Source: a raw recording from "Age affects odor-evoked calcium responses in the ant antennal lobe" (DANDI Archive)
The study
The authors image odour-evoked calcium signals in the antennal lobe of living clonal raider ants (Ooceraea biroi), about two weeks old (nurse-like) or two months old (forager-like), given general odorants, alarm pheromones or paraffin oil solvent, to ask whether odour coding differs with age.

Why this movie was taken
It is one recording of many in that collection, not selected for what it shows. A 61-day-old worker (clonal line B) received 3% propionic acid, a general odorant, triggered from 2.4 to 7.4 s. GCaMP6s reports calcium in Orco-positive olfactory sensory axons in the glomeruli. Two-photon, right antennal lobe; up is lateral, right anterior (view may be rotated or mirrored). Top row: mean of 4 planes 25-70 µm deep; bottom: 4 planes 85-130 µm deep; other depths are missed. Left: fluorescence. Right: dF/F against the first 3 volumes (dark grey none, brighter a rise, black a fall). 40 volumes, 1.21 s apart, 0 to 47.18 s; 0.385 µm per pixel. Planes were aligned in x and y only: depth shifts can cause flicker or bright and dark mottling, and bleaching slow dimming.

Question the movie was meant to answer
Does calcium in the glomeruli change with 3% propionic acid in an older ant and, if so, where, when and for how long?

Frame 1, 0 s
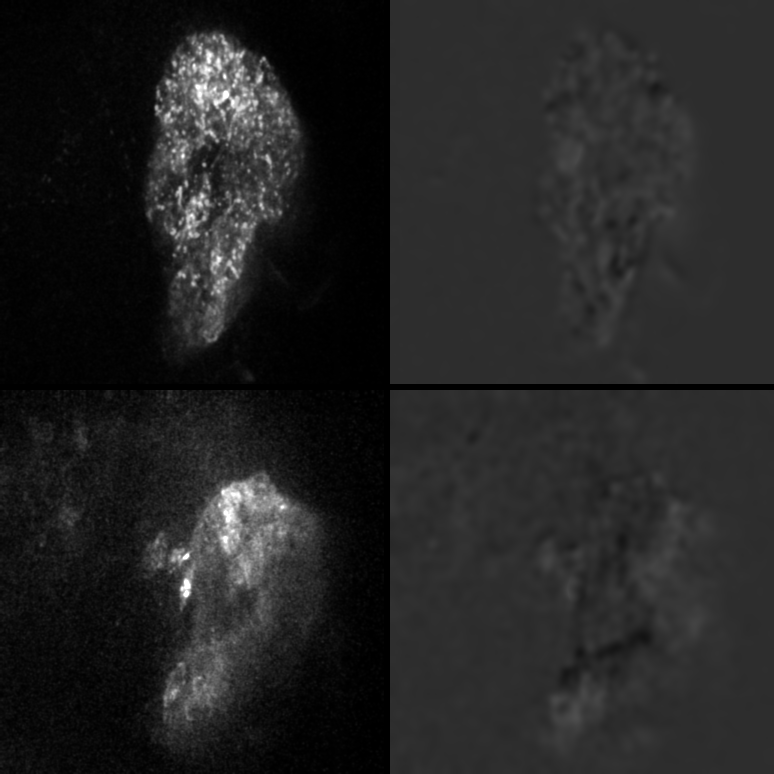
The antennal lobe is at rest, with no odour yet delivered. It is the ant's first olfactory relay. Sensory neurons in the antenna pair a tuned odorant receptor with the co-receptor Orco, and their axons end in glomeruli, small knots of neuropil where they contact projection neurons and local interneurons. In insects generally, axons sharing a receptor converge on the same glomerulus, so an odour is read as a pattern of active glomeruli; clonal raider ants have about 500. Odour-driven spikes let calcium into the terminals, which GCaMP6s reports.

The shallow planes are packed with fine, bright speckles, probably axon branches and terminals, around a dimmer core. The deeper planes show dimmer innervation with a few intense patches, partly because light scatters with depth. This brightness combines reporter level and resting calcium, so a bright spot is not necessarily an active one. dF/F is close to zero, and its faint mottling and the dark seam at depth probably reflect slight tissue movement.

The test is whether propionic acid recruits particular glomeruli. In flies, acids are detected largely through ionotropic receptors, which do not need Orco, so a strong response here is not guaranteed, and Orco-negative inputs would go unseen.

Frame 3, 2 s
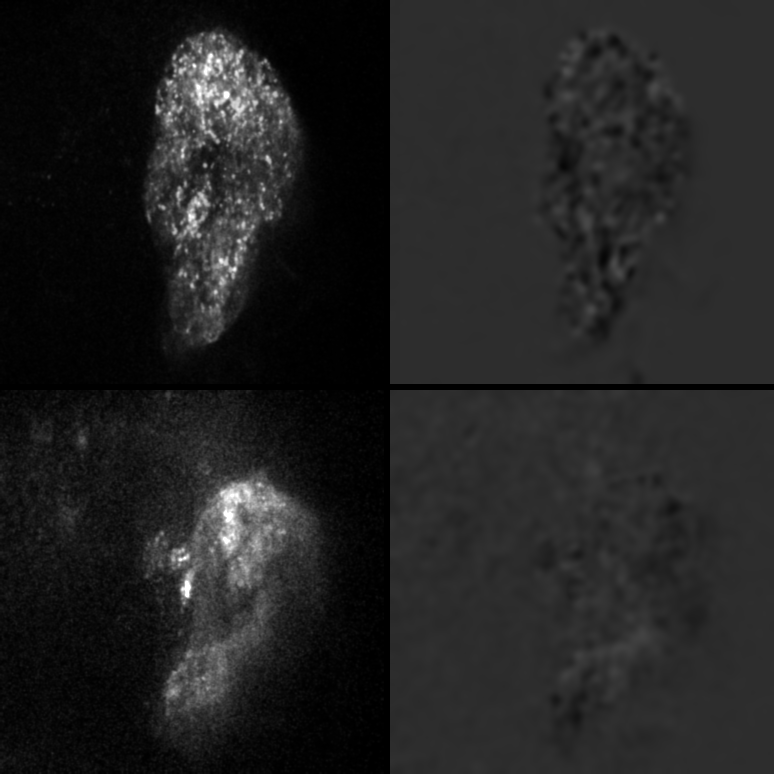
The antennal lobe is still at rest: no glomerulus has raised its calcium, as expected when the odour valve is only now being triggered and the vapour has yet to reach the antenna, enter the sensilla and open receptor channels. Sensory axon terminals keep the same speckled pattern in the shallow planes and the same few intense patches at depth.

The dark seam in the deeper neuropil has become faintly bright, while the rim and the area below the seam have gone from brighter to darker. Such paired reversals along tissue borders fit a slow shift in depth, probably from the living ant's small movements, better than firing in the axons, and support the earlier reading of the seam. They also look symmetrical because these three volumes are themselves the baseline. A real response should instead fill a compact, glomerulus-sized patch and outlast this mottling over several volumes.

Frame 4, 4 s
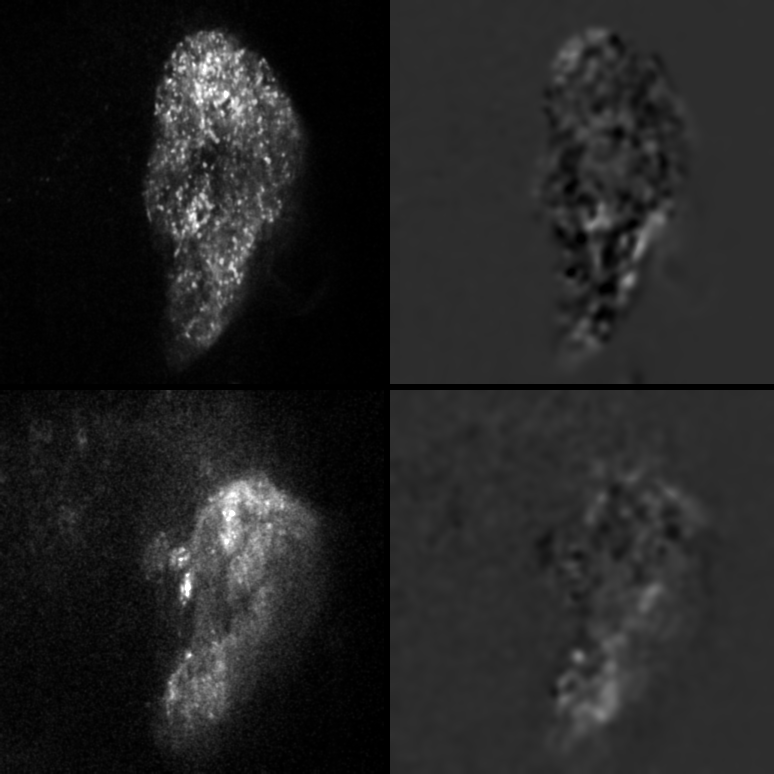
The antennal lobe has probably moved, and any odour response is not yet separable from that movement. Propionic acid has been triggered for only about a second, so the first receptor-driven calcium entry is possible. dF/F rises most in the narrow, nominally medial part of the lobe: as a thin strip along its anterior border in the shallow planes, and as a broader patch with a streak along the former seam at depth.

These rises follow tissue borders and sit beside equally strong falls in the neighbouring neuropil. The deep medial neuropil also shows more distinct speckles, including a new bright point, while some shallow medial terminals have dimmed. That exchange fits axon terminals shifting between depths, perhaps because the ant stirred as the odour arrived.

The deep medial patch is still the best candidate for real activation, since it is broader than a border line. Calcium in glomeruli should hold or grow there while the odour stays on.

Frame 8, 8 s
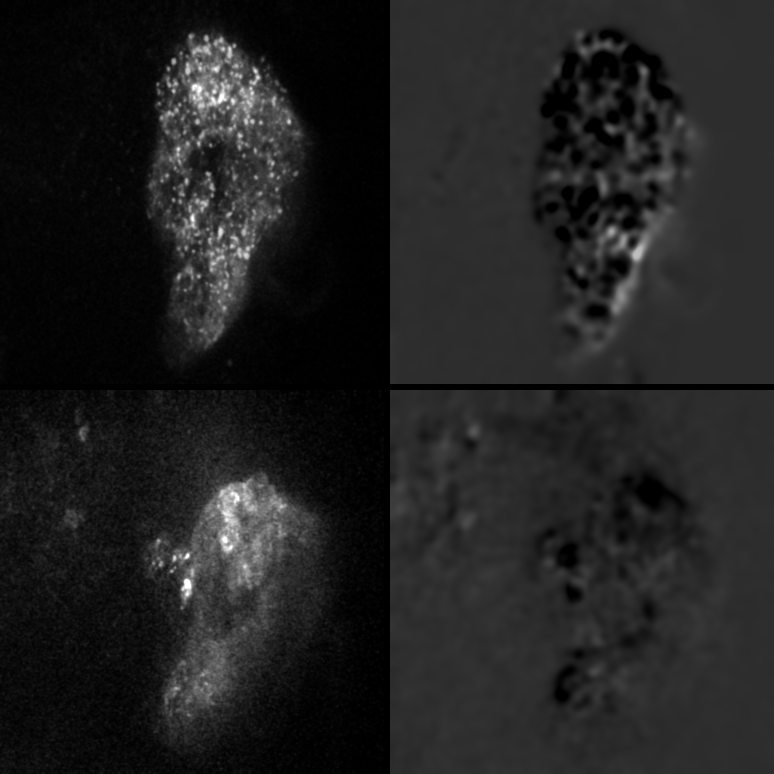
The antennal lobe shows no sustained odour response up to the end of the pulse, and the largest change, just after it, is probably a jolt of the whole brain. The deep medial patch I favoured persisted unevenly for two volumes, then faded to near baseline with the odour still on. Receptor adaptation could do that, but most of the deep neuropil quietened with it, which better fits tissue settling back toward its starting depth, so the patch is now a weaker candidate.

Within the next single volume, terminals in the shallow planes rearranged into sparser, rounder dots around a wider dim core, and dF/F fell across most of the lobe. Inhibition could lower calcium in axon terminals, but it would not redraw their pattern or change spots outside the lobe too. The ant may have reacted to odour offset, though coincidence is equally possible. A weak glomerular response could be hidden beneath this.

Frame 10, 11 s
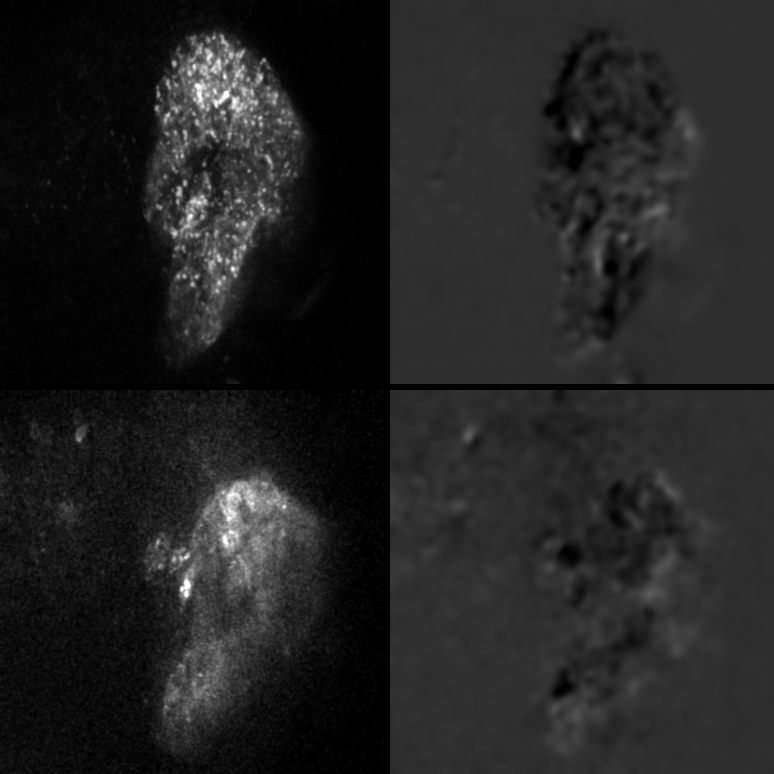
The antennal lobe is settling back after the jolt, and a first compact rise has appeared on the posterior flank of the shallow neuropil, within about 3.5 s of the valve closing. It was absent at 10 s, reaches roughly 35% above baseline at 11 s, and is only about 4 µm across, so it could be part of one glomerulus.

The shallow terminals stayed displaced for one more volume, then regained a denser pattern with a narrower dim core as most of the strong dF/F fall disappeared. That recovery supports tissue moving back, rather than release from inhibition. The return is incomplete: falls persist in the bright cluster beside the deep lobe and on either side of the new rise, so a displaced terminal is possible. However, a steadier propionic acid recording of this ant brightens at the matching site at the same time, and its ethylpyrazine recording does not, so calcium entry is likelier.

A faint, diffuse rise along the deep anterior flank borders falling neuropil, so residual displacement explains it better.

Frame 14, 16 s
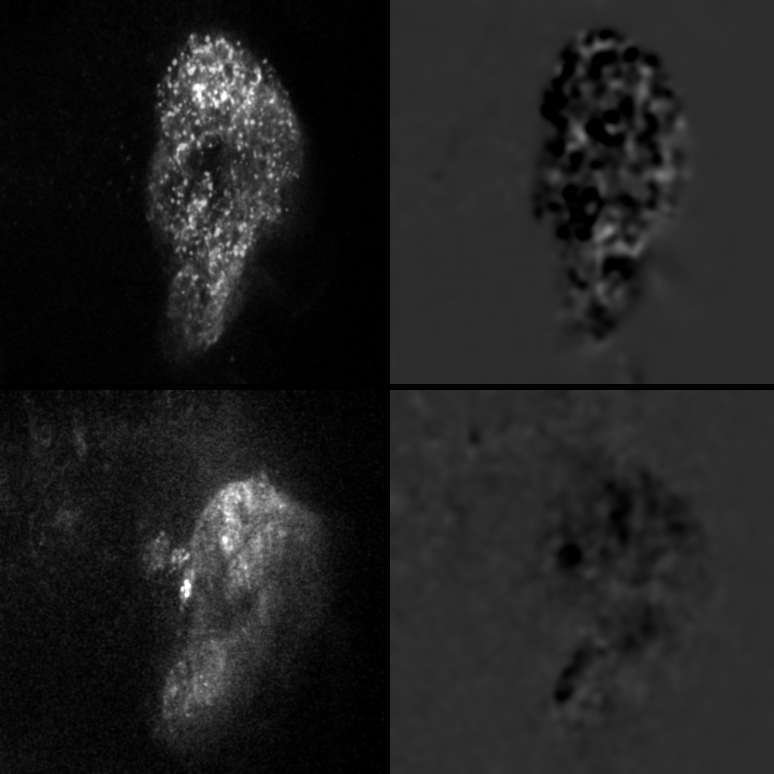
The antennal lobe has shifted again about 8 s after the pulse, while the small rise on its posterior flank has held. Near 12 s the shallow terminals came close to their starting pattern and most dF/F there flattened; they then drifted, partly recovered, and within one volume broke into sparser, rounder dots around a sharper dim core. Falls and rises now alternate across the whole shallow lobe, whereas the deep planes changed much less, probably because the movement was brief or uneven while successive depths were scanned. A second jolt without odour weakens my suggestion that the first was a reaction to odour offset.

The deep anterior rise flickered and is gone, so it fails as late activation. The posterior shallow rise instead strengthened to about 50% above baseline by 15 s, when its surroundings were quiet, and stays near 40% as the jolt darkens the rest. The falls beside it leave room for local displacement, but sustained calcium in a few axon terminals is likelier, because the matching site stays bright over the same period in a steadier propionic acid recording of this ant.

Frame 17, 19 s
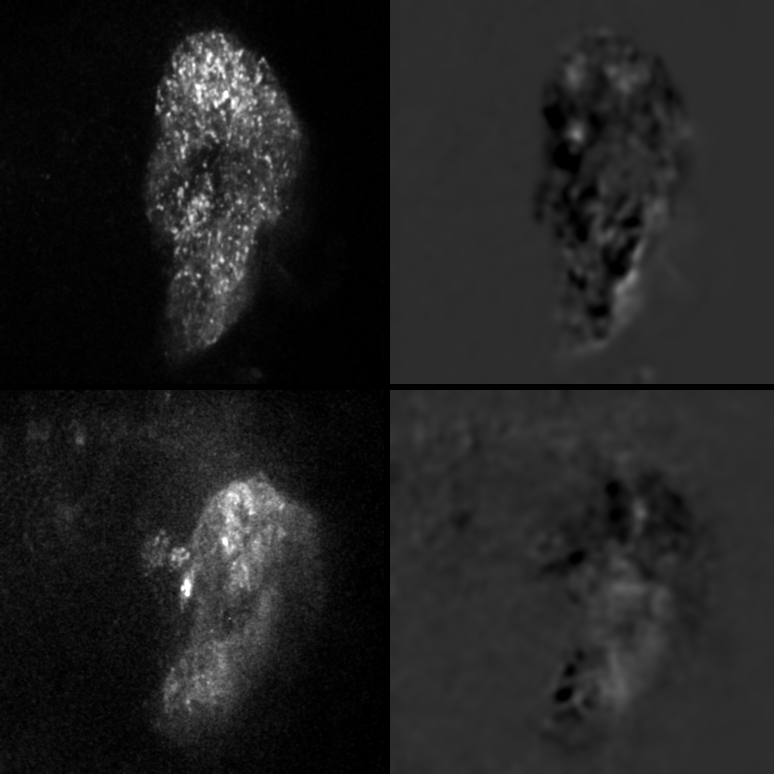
The antennal lobe slid back within one volume of the second jolt and is drifting again, and two compact rises are beginning in its lateral shallow neuropil, nearly 12 s after the pulse. By 17 s the shallow terminals had regained their denser, slightly drawn-out pattern and most dF/F flattened, too fast and too general to be calcium clearing from axons.

At 19 s the two lateral patches are each about 10% above baseline, while much of the lobe has dimmed slightly. Drift could expose brighter terminals there, but a slow calcium rise in a few glomeruli is also possible. The posterior shallow rise persists at about 50%, flanked by two falls.

Rises have also returned along the anterior border of the shallow medial lobe and, more diffusely, through the deep medial neuropil, beside falls. The deep rise appeared at 17 s, weakened at 18 s and came back broader. This resembles the 4 s pattern long after the odour, so it further weakens my early candidate: the medial lobe probably revisits a similar displaced position.

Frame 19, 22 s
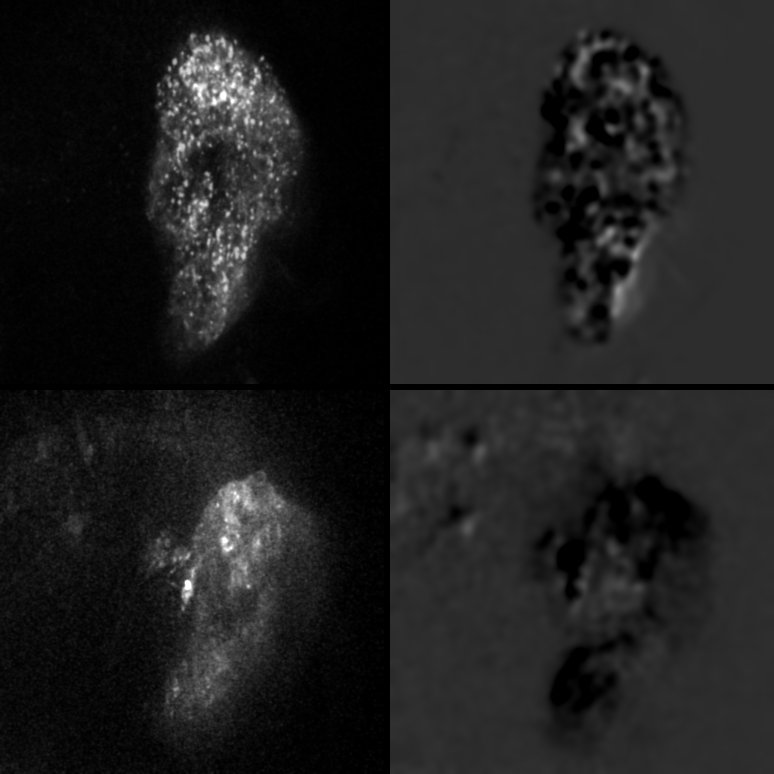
The antennal lobe has jolted a third time, over 14 s after the pulse, interrupting the slow rises in its lateral shallow neuropil. Those patches had reached about 16% and 11% above baseline at 21 s; in the jolt they drop to near baseline as the terminals become sparser, rounder dots around a sharper dim core, as at 8 and 16 s. Jolts recurring every 6 to 7 s point to repeated spontaneous movement, perhaps muscle or gut contractions or haemolymph pumping, rather than a reaction to odour.

This time the deep neuropil moved too. Falls had begun to spread there at 21 s and now cover its lateral end, the adjacent bright cluster and the medial tip. Spots outside the lobe form dark-bright pairs offset the same way, which is displacement of tissue relative to the lobe, not inhibition of axons.

The deep medial rise seen at 19 s has shrunk to a weak central patch, so it fails as a delayed response. The shallow posterior rise is hard to pick out among the mottling, but its terminals are still about 45% brighter than at the start.

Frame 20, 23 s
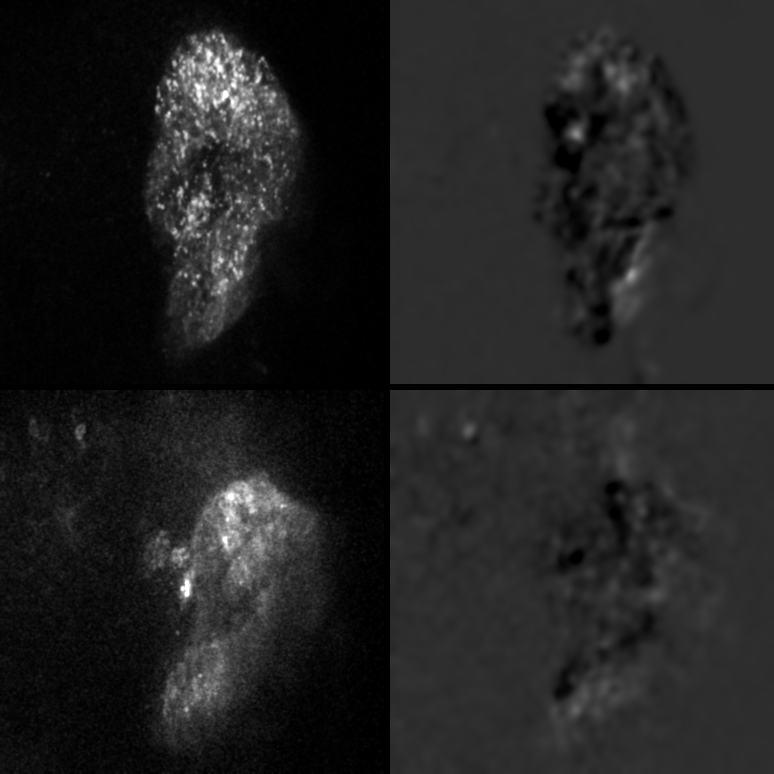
The antennal lobe has sprung back within one volume of the third jolt, and about 16 s after the pulse its compact shallow rises are again visible. The lateral patches are about 11% and 19% above baseline, and the posterior one about 60%; it kept most of its brightness through the jolt, which the mottling had only masked. Holding the same places as the tissue moves away and back fits slowly rising calcium in a few axons, although a lasting local displacement remains possible.

The shallow terminals are dense and drawn out again around a less distinct core. At depth, most falls at the lateral end have cleared, and terminals and the neighbouring bright cluster are sharper. Axons recovering from inhibition could brighten, but that would not also sharpen spots outside the lobe, whose dark-bright pairs have largely gone.

The deep medial tip has switched from a strong fall to a weak, diffuse rise, bordered by a fall on its posterior side; the paired edge and abrupt reversal favour incomplete realignment. The shallow anterior medial strip also remains raised, still following the border.

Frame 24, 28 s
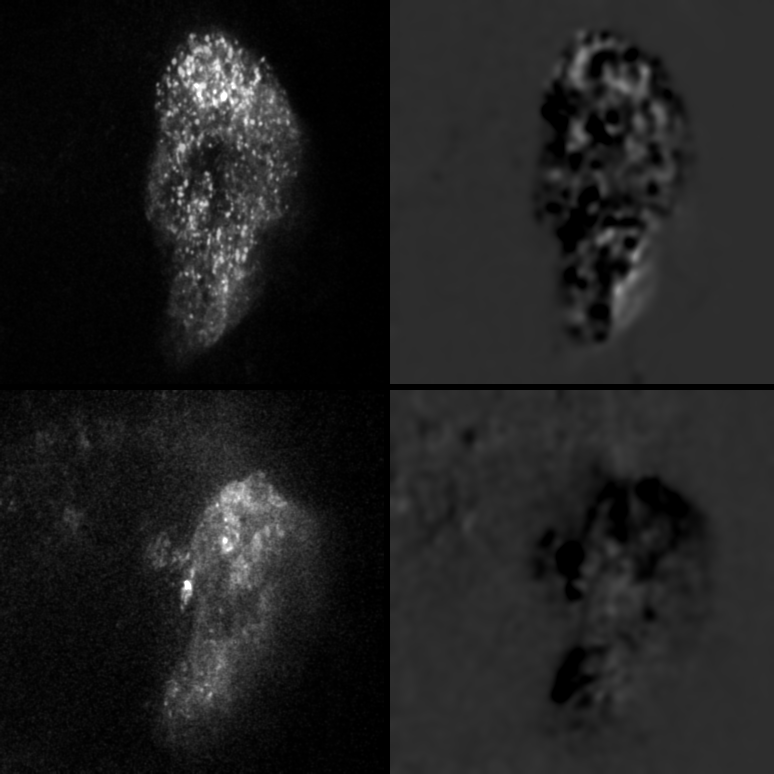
The antennal lobe has jolted a fourth time, about 20 s after the pulse, but before it did so its compact shallow rises had grown. By 27 s both lateral patches were about 30% above baseline, and the posterior one about 64%. A further weak rise was emerging in the anterior lateral neuropil. Growth from one calm volume to another fits slow calcium accumulation in particular axons better than jolts alone, although slow drift could contribute.

The shallow terminals then became sparser, rounder dots around a sharper dim core within one volume, roughly halving the main lateral rises. As at 22 s, falls cover the deep lateral end, the neighbouring bright cluster and the posterior side of the medial tip, so the tissue probably revisits much the same displaced position. The roughly 6 s spacing strengthens the case for a recurring internal movement, though its source remains unknown.

Between jolts the deep neuropil was not still: falls deepened at 24 s, eased at 25 s as the medial tip brightened, then returned at 27 s. Such quick reversals suggest smaller movements, and count against the medial rise as sustained calcium entry.

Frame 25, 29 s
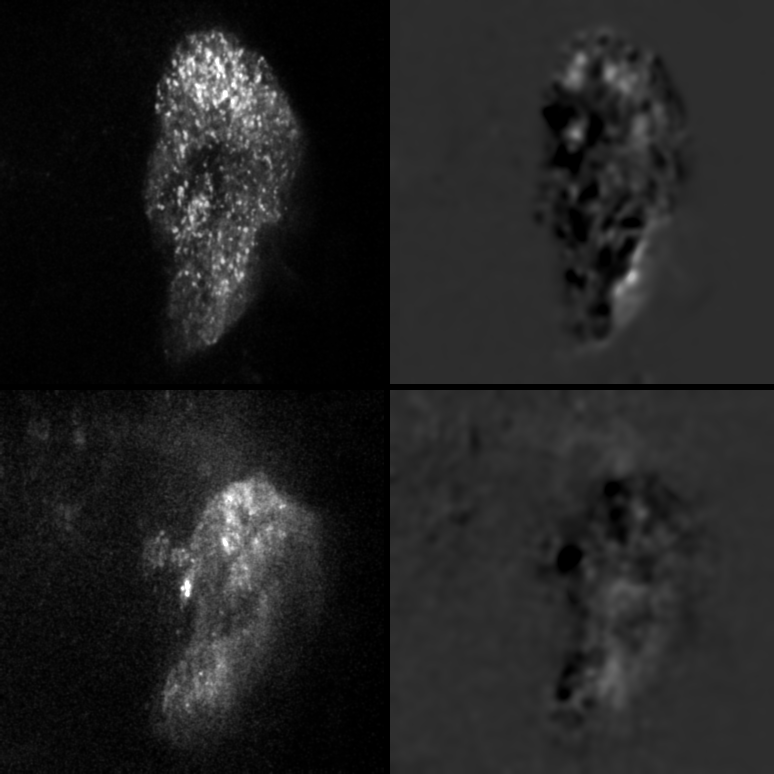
The antennal lobe has sprung back within one volume of the fourth jolt, and nearly 22 s after the pulse its compact shallow rises are back. The two lateral patches are about 23% and 38% above baseline and the posterior one about 56%, while the anterior lateral patch has risen to about 13%. Recovery of earlier positions would restore old brightness, but this last patch is higher than before the jolt, which suggests that calcium is still climbing there.

The shallow terminals are again dense and drawn out. Most falls have lifted from the deep lateral end, too fast and too widely for axons recovering from inhibition. The deep central and medial neuropil now carries a broader, weak rise that ends against a residual fall on the posterior side of the medial tip, and the shallow anterior medial strip has brightened along its border. These resemble the arrangement after the third jolt, so the medial tissue probably settles into the same offset position.

One compact fall in the cluster beside the deep lobe outlasts the rebound, probably because a bright structure there has been lastingly displaced from its baseline place.

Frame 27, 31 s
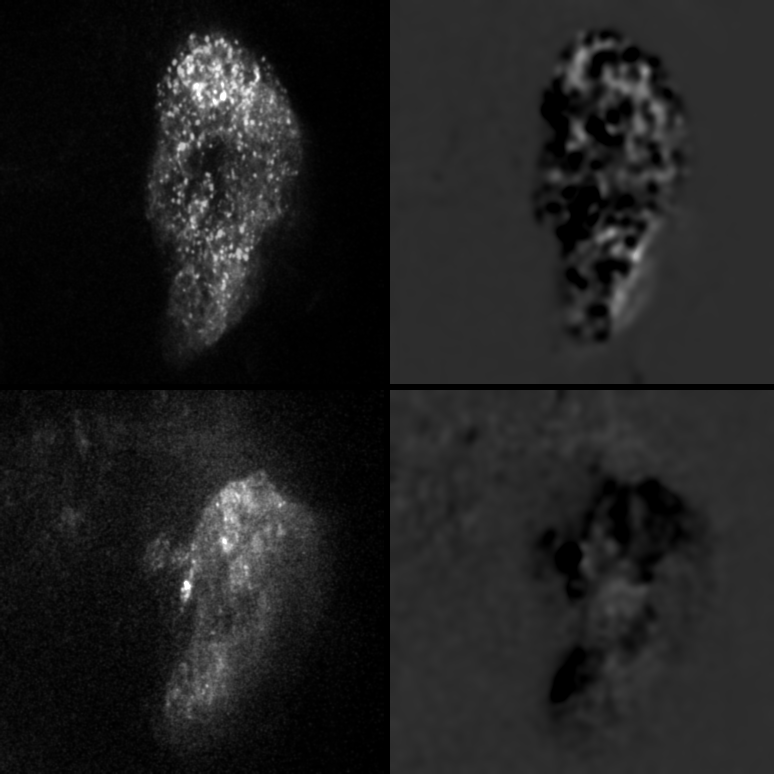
The antennal lobe has jolted a fifth time, about 24 s after the pulse, once more cutting into the lateral shallow rises without abolishing them. At 30 s the two lateral patches stood about 36% and 43% above baseline; they are now near 20%, whereas the first jolt at 8 s took the same places more than 20% below it. The upward shift between similar displacements supports slowly accumulating calcium, although the lobe's position need not match exactly.

The shallow terminals stayed dense and drawn out through 30 s, then became sparser, rounder dots around a sharper core. This jolt came only about 3.6 s after the fourth, so my roughly 6 s rhythm was too regular; the source may be irregular, or volumes 1.21 s apart may miss some movements.

The deep neuropil changed first, as before the third and fourth jolts: at 30 s falls were already spreading over its lateral end, and by 31 s they had deepened. Displacement probably builds at depth before the shallow planes show it. A weak central rise at depth has lasted all three volumes, but a similar patch accompanied the third jolt, so displacement remains likelier there.

